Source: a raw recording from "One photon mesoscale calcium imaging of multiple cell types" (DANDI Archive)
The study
A collection of one-photon widefield recordings of mouse dorsal cortex with GCaMP6 in excitatory neurons or in PV, SOM or VIP inhibitory interneurons. Excitatory-line mice were imaged awake and anaesthetised, interneuron lines awake, so that cortex-wide activity can be compared across brain states and cell types.

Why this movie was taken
It is one recording of many, from awake mouse SOM09 with GCaMP6 in somatostatin (SOM) interneurons; no stimulus or behaviour is recorded. Both hemispheres are seen from above, front at the top. Left: raw fluorescence at 470 nm excitation, blood vessels dark. Right: 470 nm dF/F minus 395 nm (largely calcium-insensitive reference) dF/F, each against the pixel's median in this clip; brighter means more calcium, black -4.2%, white +9.8%. The signal is pooled; single cells are not resolved. Each wavelength was taken at 10 Hz; three raw frames are averaged per movie frame (0.3 s), 200 frames, 0 to 59.7 s, an excerpt of a longer run. The right panel is smoothed, with dim and saturated pixels damped. No motion or bleaching correction; vessel-shaped changes and flicker outside the brain are residual blood or movement signals. Scale is not reliably recorded; the picture may be mirrored.

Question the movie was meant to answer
How does pooled SOM interneuron calcium vary over space and time across both hemispheres in an awake mouse, if it varies at all?

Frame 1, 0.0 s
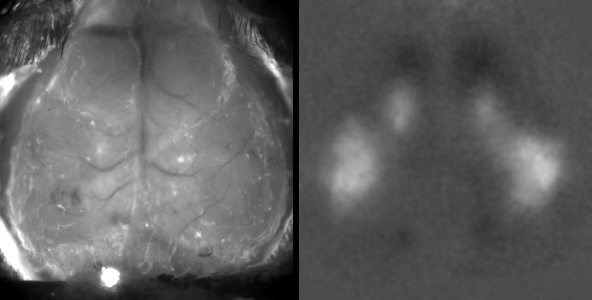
SOM interneurons are inhibitory cells scattered through the cortical layers, and in this mouse they carry GCaMP6, so the corrected signal reports their pooled calcium, a slow proxy for spiking. Many are Martinotti cells, whose axons climb to layer 1 and inhibit the distal dendrites of pyramidal neurons. In other work they are driven strongly by local pyramidal firing, inhibited strongly by VIP interneurons (PMC4960236) and modulated by arousal and movement. Simulations of excitatory-line mice put about a tenth or less of widefield light in layer 1 and most of it deeper (PMC7647397), so the pool probably mixes dendrites, axons and somata. The recording asks whether this inhibition varies as one cortex-wide signal or region by region in an awake animal.

The clip opens with SOM activity already regional and nearly mirror-symmetric. A large lateral territory in each hemisphere is well above its own median, with a smaller, weaker focus in front and nearer the midline; on one side a faint bridge joins the two. Frontal cortex sits slightly below its median, and most medial and posterior cortex is near it. The positions suggest whisker somatosensory cortex coupled with motor cortex. In barrel cortex, superficial SOM cells hyperpolarise at whisking onset but are excited by rapid repeated touch (PMC10263341), so touch or another movement is a better guess than free whisking, but neither area borders nor behaviour were recorded. The patches do not follow the vessels in the raw view, so blood alone is an unlikely source. Their onset preceded this excerpt.

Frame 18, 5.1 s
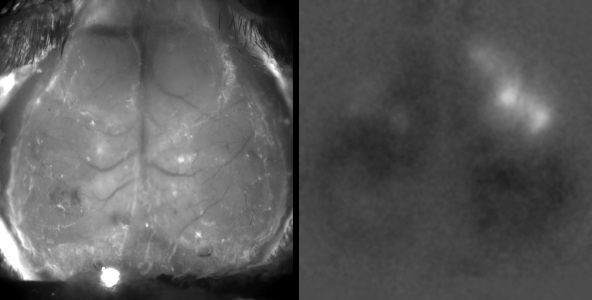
SOM interneurons are recruited in a rapid sequence of regional patterns, so their inhibition is not simply one cortex-wide signal. By 0.9 s the lateral and frontal-medial patches have strengthened, merging into a band in one hemisphere. At 1.8 s calcium jumps beside the midline in both hemispheres, probably including limb somatosensory and motor cortex. This shift could be a travelling wave or successive body-part inputs. Most of it collapses by 2.4 s, and an anterolateral strip on each side falls about 1.6% below its median, then rises to about 2% above it by 3.3 s. That quick reversal fits changing local excitatory drive or VIP inhibition better than slow blood signals.

At 4.2 to 4.5 s SOM cells in paired frontal-medial and lateral foci are recruited again, weakly and about equally on the two sides. The shared drive then fails on one side only: by 5.1 s one anterolateral strip is strongly active, with two foci, while the same strip opposite has dropped below median. Callosal or shared input therefore does not always keep the hemispheres matched; a one-sided movement or touch is possible. Posterolateral cortex is now below median on both sides. The 470 nm signal falls there while the reference stays flat, so reduced SOM activity is more likely than blood.

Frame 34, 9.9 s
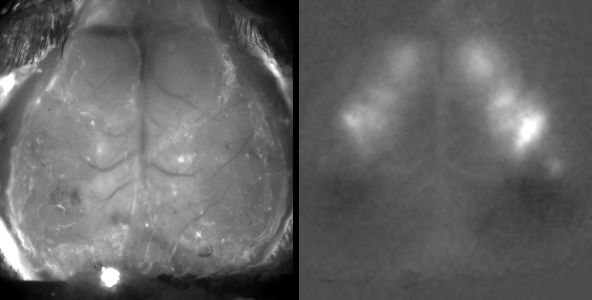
SOM interneurons in the anterolateral strip become active again, now in both hemispheres, so the same cortical territory can be recruited on one side or on both. The one-sided burst is nearly gone by 6.0 s, when SOM cells in a posterior patch of that hemisphere, possibly visual cortex, are briefly active, with a weaker counterpart opposite. By 6.6 s calcium is below median across frontal and lateral cortex on both sides, lowest at about 7 s. The 470 nm signal itself drops about 2.5% while the 395 nm reference is slightly raised. Added blood would dim both, so lost excitatory drive or VIP inhibition explains this dip better.

Paired anterolateral patches rise by 7.5 s, while medial frontal cortex is still low, and extend into oblique bands by 8.4 s. They fall to about half that strength by 9.3 s, then strengthen by 9.9 s with distinct foci, strongest in the previously active hemisphere. This renewal suggests fresh drive rather than slow indicator decay, perhaps from forelimb or orofacial movement. Cortex just behind the bands stays low, so inhibition remains regionally divided.

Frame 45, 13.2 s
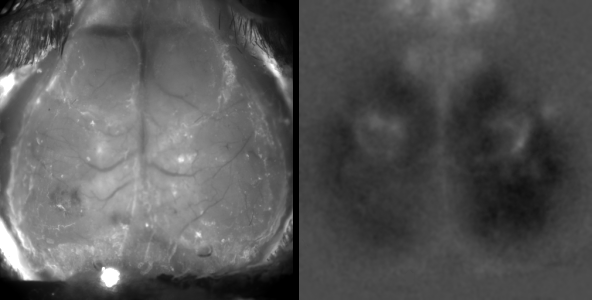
SOM interneurons in paired lateral and frontal-medial territories peak together, then the signal falls across most dorsal cortex. By 10.5 s the oblique bands have separated into two foci per hemisphere. By 11.1 to 11.4 s the two frontal foci match, but the lateral cores stay unequal: the 470 nm signal reaches about 14% above median in one and about 9% in the other, although both look similar because the corrected signal reaches the top of its range. This fits shared but unequal drive to somatosensory and motor cortex, through corticocortical, callosal or common thalamic input, perhaps during movement. A small one-sided posterolateral patch is also active. Signal beside the posterior midline might include retrosplenial cortex, but vessels there brighten in the reference too, so blood or movement contributes.

All of these foci weaken from 12.0 s. Between 12.6 and 13.5 s much of both hemispheres drops below median, leaving faint remnants in the lateral cores. The 470 nm signal itself falls about 2 to 3% while the reference stays at or slightly above its median, so added blood absorption is not the cause; lost excitatory drive or VIP inhibition could quiet SOM cells. Signal in front of frontal cortex rises and persists, but its reference rises as well, so it is only partly, if at all, olfactory-bulb activity.

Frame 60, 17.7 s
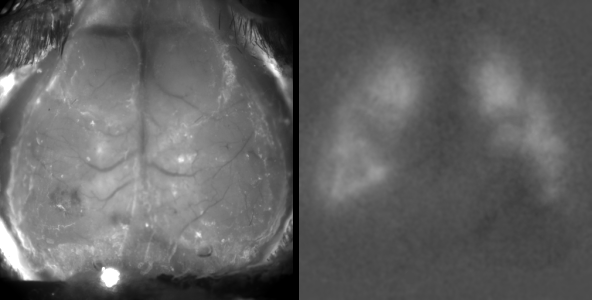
SOM interneurons in the somatosensory-motor band go from their deepest low so far to renewed bilateral activity. By 13.8 s the lateral remnants are gone, and by 14.7 s the dip has narrowed to an oblique frontal-to-lateral band in each hemisphere, while medial and posterior cortex recover. The low covers most of the territory active at 11 s, as expected if SOM cells lost their local excitatory drive. Delayed blood absorption would dim both wavelengths, yet the 470 nm signal is down 3 to 4% while the reference is not below its median, so most of this low is probably reduced calcium.

The return is sharper. Small lateral foci begin to lift at 15.6 to 15.9 s and paired frontal-medial foci join them by 16.2 s, too focal and quick for blood recovery alone. Activity dips at 16.5 s; frontal patches then enlarge by 16.8 s as the more medial of one hemisphere's lateral foci fades. By 17.7 s lateral cortex has joined on both sides, extending furthest back in one hemisphere as a bright-edged patch, possibly whisker cortex. Lateral foci are at least as early in the first step, and frontal cortex leads in the second, so motor and sensory territories have no fixed order here.

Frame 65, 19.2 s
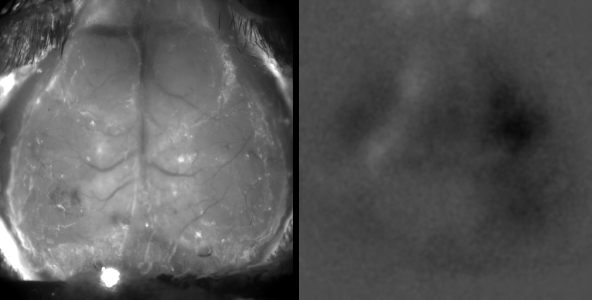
SOM interneurons lose their shared bilateral activity within about 1.5 s, and the two hemispheres part ways as it ends. Frontal and lateral calcium is already weaker at 18.0 s and falls faster in the hemisphere opposite the bright-edged patch, where frontal cortex is near its median by 18.3 s. At 18.6 s SOM cells are briefly recruited again in that hemisphere's lateral patch and in the other's frontal focus. Such local rebounds during a general fall suggest fresh, uneven excitatory drive rather than indicator decay alone.

By 19.2 s one hemisphere keeps only a thin oblique band linking its former frontal and lateral foci, possibly along the motor-somatosensory border. Roughly mirror-placed lows occupy anterolateral cortex, much deeper in the faster-falling hemisphere. There the 470 nm signal alone is about 3% below median while the reference is unchanged, so residual blood absorption explains little of it. Withdrawn pyramidal drive or VIP inhibition could quiet SOM cells there.

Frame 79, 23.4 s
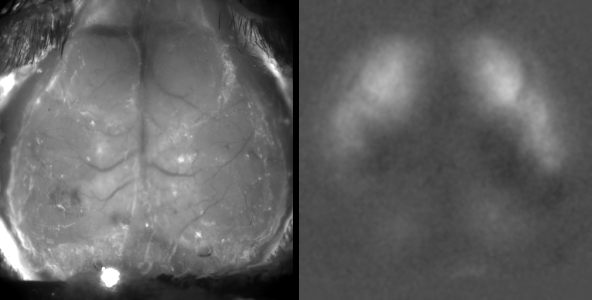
SOM interneurons swing from a deep anterolateral low to activity beside the midline, then to two anterolateral activations. By 19.8 s the last oblique band has gone. At 20.1 s SOM calcium rises beside the midline on both sides, by about 2% within 0.6 s, perhaps in limb sensorimotor or parietal cortex, and stays raised to 20.7 s while paired anterolateral lows persist, deeper in the faster-falling hemisphere. At 21.0 s a lateral focus leads in that hemisphere, and at 21.3 s SOM cells are active across the former lows on both sides, most strongly where the low was deepest. A reversal within 0.6 s, from a low seen at 470 nm itself, fits renewed pyramidal drive better than blood recovery.

By 21.9 s these strips have weakened, while SOM cells in the opposite hemisphere's posterolateral cortex form a compact focus. A weaker counterpart follows 0.3 s later, so a one-sided sensory input, perhaps from the whiskers, with weaker shared or callosal drive could explain it. The focus is fading by 22.8 s, and by 23.4 s frontal SOM activity is strong and nearly symmetric, with lateral extensions, possibly in orofacial motor and sensory cortex. Oblique lows lie behind it, partly overlapping the 21.3 s activation.

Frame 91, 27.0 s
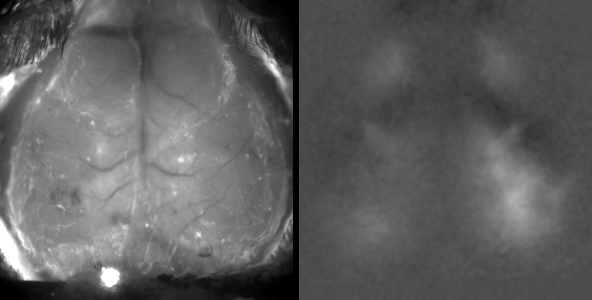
SOM interneurons shift their activity from frontal to posterior cortex, through a period when both are recruited. Frontal calcium stays high to 24.0 s and weakens at 24.6 s as paired posterior foci, faint since about 23.7 s and possibly in visual cortex, rise steeply. Frontal calcium then recovers by 25.2 s. A renewed frontal burst over persisting posterior activity suggests separate excitatory drives rather than one spreading wave. The posterior foci peak together at 26.1 s, one about twice as strong as the other, and by 26.4 s the frontal pair has faded. By 27.0 s the stronger posterior activity extends forward and toward the midline as an oblique band, probably into parietal or limb somatosensory cortex, while the opposite patch fades. A wave or sequential inputs could produce this.

Between the active zones, the oblique low is deepest in one hemisphere at 24.0 to 24.3 s, nearly gone at 25.2 s, bilateral at 25.5 to 25.8 s and mostly gone again at 26.4 s. Such quick swings favour fluctuating pyramidal drive or VIP inhibition over slow blood absorption. A thinner low returns by 27.0 s; the reference is dimmed there too, so blood may contribute to that one.

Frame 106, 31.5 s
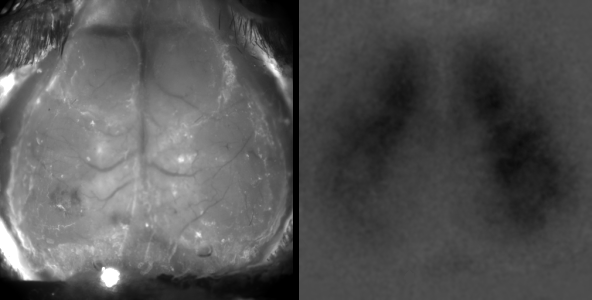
SOM interneurons are recruited into one of the most extensive bilateral patterns so far, then the somatosensory-motor territory falls well below its median. The one-sided posterior band weakens by 27.6 s, as fainter SOM activity flanks the midline on both sides and anterolateral cortex dips, most in one hemisphere. By 28.5 s calcium is strong along a lateral-to-posterior arc in each hemisphere, and at 28.8 to 29.1 s the lateral cores and weaker frontal-medial foci peak. Several compact foci within the arc suggest excitatory drive to distinct territories, possibly whisker, parietal and visual cortex, perhaps during movement or arousal.

By 29.4 s the arcs are weaker while medial cortex is broadly raised, and at 30.0 s mainly medial strips with posterior tips remain. Medial SOM cells thus outlast most lateral ones, so the decline is regional.

Frontal-to-lateral lows appear by 30.6 s and deepen by 31.5 s. In frontal cortex nearly all of the low is a fall in the 470 nm signal, so withdrawn pyramidal drive or VIP inhibition is likely. In lateral cortex more than half of it comes from a brighter reference, the opposite of added blood absorption, so SOM cells there are less suppressed than the depth suggests.

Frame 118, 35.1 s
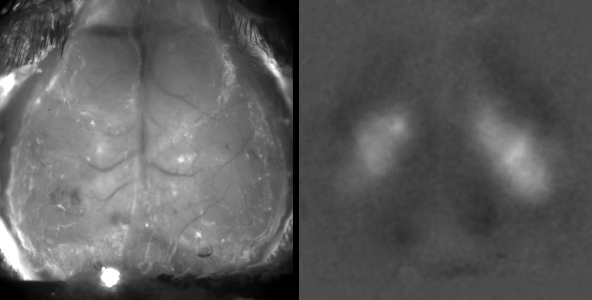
SOM interneurons stay quiet across much of frontal and lateral cortex for about two more seconds, then are recruited abruptly in both hemispheres' central-lateral cortex. The lows partly lift at 32.1 s, when the posterior midline brightens in the reference as well as at 470 nm, a blood or movement signal, but are deep again by 33.3 s without a strong widespread activation between. The 470 nm signal itself is then 2.5 to 3% down while the reference is slightly up. Lost pyramidal drive or VIP inhibition therefore fits better than a delayed blood response.

Within this low, one hemisphere shows a narrow anterolateral streak at 32.7 s and again, more strongly, at 33.6 to 33.9 s. It lies in the lateral core that was most active near 11 s and is absent from the reference, so a small SOM territory reactivated in place is more likely than movement.

From 34.2 to 34.5 s a compact focus of SOM activity leads in the opposite hemisphere. By 35.1 s both sides carry strong oblique bands, longer in the later-starting hemisphere, while frontal cortex is near or slightly below its median. Shared input to limb or whisker somatosensory cortex, or callosal spread, could produce this.

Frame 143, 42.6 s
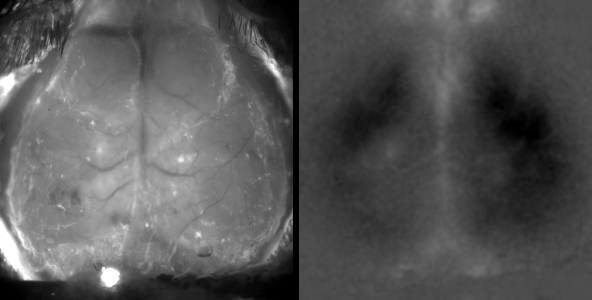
SOM interneurons go through one more bilateral recruitment, then a deep low that mixes reduced activity with a blood or movement signal. The central-lateral bands are gone by 36.3 s, leaving oblique lows that become shallower by 37.5 s, when a faint focus appears in one hemisphere. At 37.8 s SOM cells are recruited within one step on both sides, most strongly there. By 38.7 to 39.0 s posterolateral foci and medial bands reaching forward are active, perhaps in whisker or limb somatosensory and parietal cortex. Anterolateral cortex dips just ahead of them, most clearly in the hemisphere with the stronger focus, which suggests local withdrawal of pyramidal drive or VIP inhibition.

By 40.2 s only a thin band persists there. SOM cells in paired far-lateral foci are then briefly active at 40.5 to 41.1 s, so the decline is not uniform, before the lows deepen again at 41.4 s. At 42.0 s the midline and its branching vessels brighten abruptly at 470 nm and in the reference alike, from less blood or from movement, and the frontmost signal rises with them, which weakens an olfactory-bulb reading. By 42.6 s the lows are broader. The 470 nm signal is down about 3% in one hemisphere, so SOM calcium probably falls, but the raised reference adds about 1% of apparent depth.

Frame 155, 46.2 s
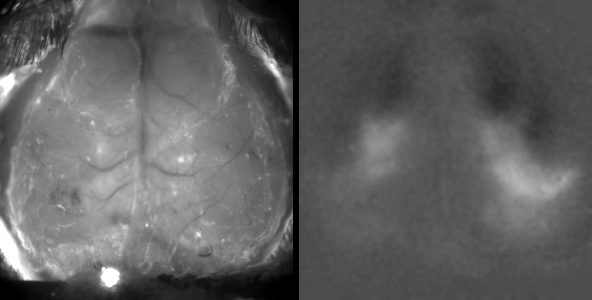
SOM interneurons emerge from the long low in two steps, first posteriorly, then in central-lateral cortex. The frontal-to-lateral lows deepen smoothly until 43.8 s, most in the hemisphere that was already lower, and the 470 nm signal alone is then 3 to 4% below median on both sides. The midline and frontmost signals then fade, in the reference too, supporting a shared blood or movement component in them. At 44.4 s SOM cells are recruited in a broad posterolateral patch with a dimmer centre, possibly in visual cortex, while the opposite hemisphere has only a small lateral focus.

By 45.0 s that activity has largely faded, yet oblique anterolateral lows remain, sharply bordered by near-median cortex behind. By now a reference still raised by 1.5% supplies about half of their depth, so SOM suppression there is milder than it looks. Between 45.6 and 46.2 s the posterolateral patch returns and SOM cells along the low's border become strongly active: a compact patch in one hemisphere, a longer band curving laterally in the other. Such rapid recruitment fits renewed drive to limb or whisker somatosensory cortex, shared but unequal between sides, while frontal cortex stays low.

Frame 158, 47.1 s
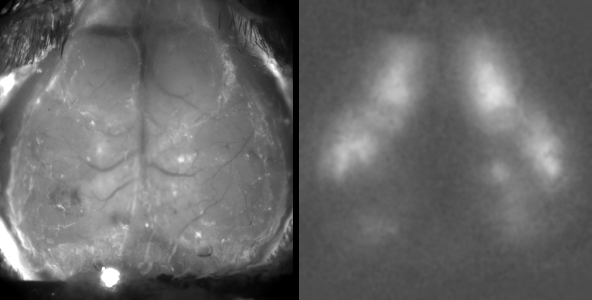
SOM interneurons hand their activity from central-lateral cortex to the lateral and frontal-medial territories, reversing the frontal low within about 0.6 s. By 46.5 s the earlier patch is fading in one hemisphere, and the other's band keeps mainly its lateral part while the lows become shallower. At 46.8 s SOM cells are active further laterally on both sides, and separate paired frontal foci appear. By 47.1 s frontal calcium has risen steeply on both sides, about a quarter higher in one, with oblique bridges to the lateral patches. A compact central focus and weak posterior patches are left over, the focus already fading.

Blood clearance alone is unlikely to turn a low into strong activity so fast, so renewed pyramidal drive is more probable. The separate frontal foci fit recruitment through somatosensory-motor connections or shared input better than one smoothly spreading wave. Lateral cortex rises slightly before frontal cortex here, as the first lateral foci did near 16 s. Touch or movement could drive this, but none was recorded.

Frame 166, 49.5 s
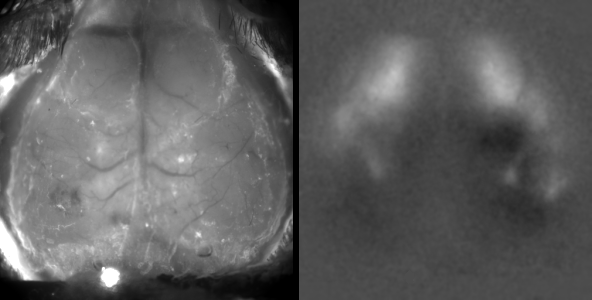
SOM interneurons complete the frontal-lateral recruitment, lose most of it within about 0.6 s, and are then recruited again mainly in frontal cortex. The separate territories strengthen at 47.4 s and by 48.0 s form a nearly continuous band in each hemisphere, as weak posterior activity disappears. This fits shared drive to linked motor and somatosensory cortex, perhaps during movement or touch. The compact central focus almost vanishes, then returns by 48.0 s, so it was probably driven afresh.

By 48.6 s frontal calcium has faded more than the lateral cores. By 49.2 s this order reverses: paired frontal foci are strong again while lateral activity shrinks to remnants, so the two territories can be driven separately.

Medial cortex darkens from 48.3 to 48.6 s, and by 49.5 s the deepest low directly abuts one active frontal focus. It is present in the 470 nm signal while the reference is slightly raised, so together with the sharp border it favours withdrawn pyramidal drive or VIP inhibition over blood absorption.

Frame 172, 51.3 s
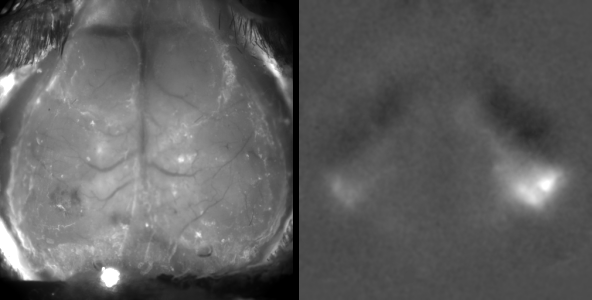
SOM interneurons give up the frontal activation within about a second, then are recruited strongly in posterolateral cortex, mostly on one side. The paired frontal foci hold until 49.8 s and fade almost together by 50.7 s, suggesting a shared drive that ends. Medial cortex rises to about 1% above its median at 50.4 s, while the low extends laterally. By 51.0 s it forms an oblique strip in one hemisphere, with a shallower counterpart opposite, partly covering the lateral territory just active. At 50.7 s this strip reflects a brighter reference rather than a fall at 470 nm. By 51.3 s the 470 nm signal has dropped too, by almost 1%, so SOM cells there probably lose pyramidal drive only mildly.

Posterolateral SOM calcium appears on both sides at 51.0 s and by 51.3 s is far stronger in the hemisphere with the deeper low. Its two-peaked core lies near the earlier lateral remnant, with a faint tail reaching toward the midline. This fits fresh, lateralised input, perhaps to whisker cortex, with weaker shared or callosal drive opposite; blood alone is unlikely to rise so fast and locally.

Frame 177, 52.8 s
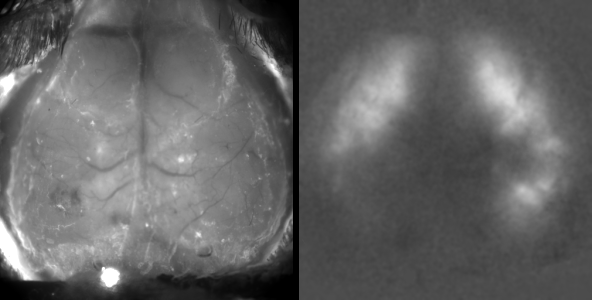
SOM interneurons again shift their activity from posterolateral cortex to the frontal-lateral territory, and the front returns bilaterally although the posterior activity was mostly one-sided. The posterolateral focus peaks at 51.6 s as the anterolateral lows deepen on both sides. By 51.9 s SOM cells at the front and outer edge of those lows are becoming active, leaving narrower lows behind them, and a weak central focus briefly appears in the opposite hemisphere.

By 52.2 s broad bands largely occupy the former lows; they pause at 52.5 s and strengthen by 52.8 s. Blood clearance is unlikely to reverse a low within 0.6 s, so pyramidal drive to motor and somatosensory cortex has probably returned. The sequence resembles that of 45 to 47 s, hinting at a recurring alternation between networks, perhaps tied to movement.

The posterolateral focus fades more slowly and is still visible at 52.8 s, through lingering input or indicator decay. A thin lateral bridge now links it to the band ahead, while medial cortex dips slightly.

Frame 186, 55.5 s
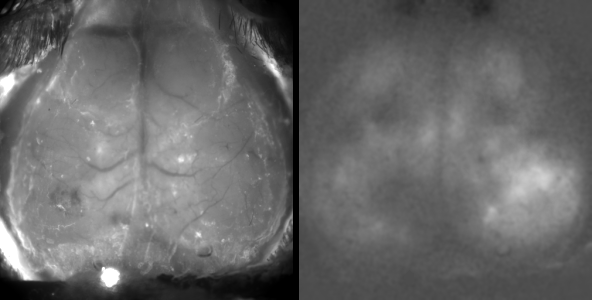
SOM interneurons again shift from frontal-lateral to posterior cortex, this time with a medial component. After the frontal bands peak at 53.1 s, they and the one-sided posterolateral patch weaken together by 53.7 s. The patch and one frontal band partly recover at 54.0 s, the other frontal band barely. The reference hardly changes between these moments, so a common fluctuation in drive probably reaches these separate territories rather than movement. The posterolateral patch changes shape and stays active through 54.6 s, which fits continuing input better than the indicator decay I allowed at 52.8 s. A reference dimmed by 1 to 1.5% there, probably by blood, inflates its apparent strength.

By 55.2 s the frontal bands have shrunk to foci, with oblique lows behind them, while SOM calcium rises along the midline. At 55.5 s paired medial foci are clearer, perhaps in limb motor cortex, and the posterolateral activity has spread abruptly backward and inward, possibly into visual cortex. The opposite hemisphere has only a fainter, broad counterpart, so shared or callosal drive is again unequal. The frontmost signal stays low as medial cortex rises, mainly at 470 nm, so lower olfactory-bulb activity is possible.

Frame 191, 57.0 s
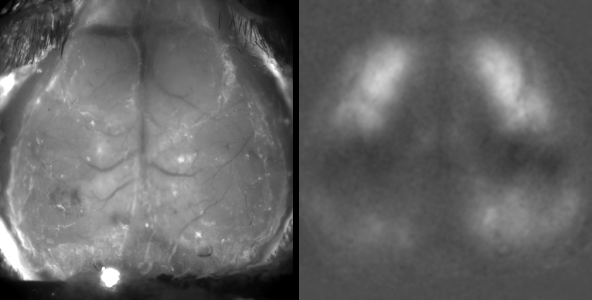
SOM interneurons add a strong, almost symmetric frontal recruitment to posterior activity that continues, so the pattern seen at 55.5 s broadens rather than reverses. At 55.8 s about three quarters of dorsal cortex is clearly above its median, the widest recruitment so far. Paired frontal foci rise by 55.8 s, are strong by 56.1 s and then hold while extending back and laterally as oblique bands. The sustained, matched rise fits shared drive to motor and neighbouring sensory cortex, perhaps orofacial or forelimb, during a movement that was not recorded.

Posterolateral SOM cells dim at 56.1 s as activity moves rearward, peaking at 56.4 s in the rear part of their former patch with a counterpart about half as strong opposite, before fading. Frontal and posterior territories can thus be active together, so the alternation I suggested at 52.8 s is not strict.

Between them a low deepens to 57.0 s, most in the hemisphere with the stronger posterior patch, and covers the patch's former front edge. Here the reference dims along with the 470 nm signal, as extra blood after recent activity would make it. Withdrawn pyramidal drive or VIP inhibition may add to it. The medial foci are nearly gone.

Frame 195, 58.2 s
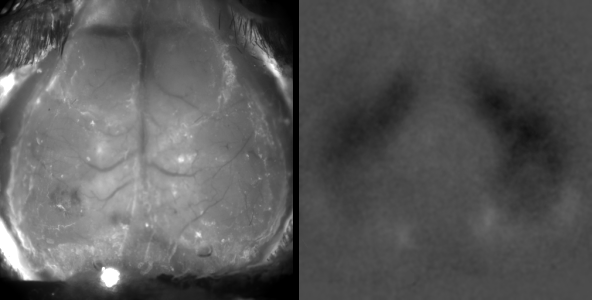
SOM interneurons move from frontal recruitment to a brief medial-posterior one, then lose nearly all of it by 58.2 s. By 57.3 s the frontal bands have weakened sharply, while paired patches beside the midline rise abruptly and posterior activity becomes more bilateral. The medial patches, perhaps limb sensorimotor cortex, appear separately from the fading bands, so a new drive, possibly from a change in movement or posture, fits better than a spreading wave. They outlast most frontal activity at 57.6 s, then fade toward median.

A thin low separates the frontal and medial territories by 57.6 s, then deepens and joins the lateral lows as an oblique band in each hemisphere. It covers the inner and rear parts of the former bands, while their front tips return only to about median. By 58.2 s the 470 nm signal alone is about 2 to 2.5% down in this band while the reference is at its median, so withdrawn pyramidal drive or VIP inhibition explains it better than delayed blood absorption. Only small posterior remnants persist.

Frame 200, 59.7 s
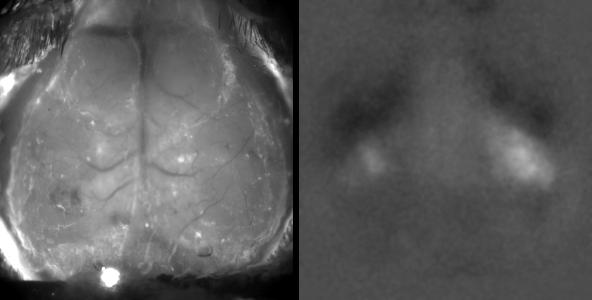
SOM interneurons behind the oblique lows are recruited in two steps, weakly and then strongly, ending the brief quiet. At 58.5 s a faint patch appears in the hemisphere with the deeper low, as far-lateral foci rise again on both sides, strongest at 58.8 s, possibly in auditory cortex, though movement at the brain's edge could contribute. The patch thins to a strip by 59.1 s, while faint frontal foci come and go. By 59.4 s SOM calcium there has surged, with a smaller compact focus opposite, so a second, stronger drive probably reached whisker or limb somatosensory cortex, with unequal shared or callosal input.

At 59.7 s both patches persist, slightly weaker, and medial cortex rises broadly. Lows still border them sharply, but by now they come mostly from a reference raised by about 1%; the 470 nm signal is close to its median, so SOM cells there are no longer strongly suppressed. Similar patches behind lows appeared at 35 and 46 s, suggesting a recurring pattern; the clip ends before showing whether frontal recruitment follows, as at 47 s. Across this minute, pooled SOM calcium combined a shared rise and fall with regional patterns, usually in both hemispheres but with larger swings in one.

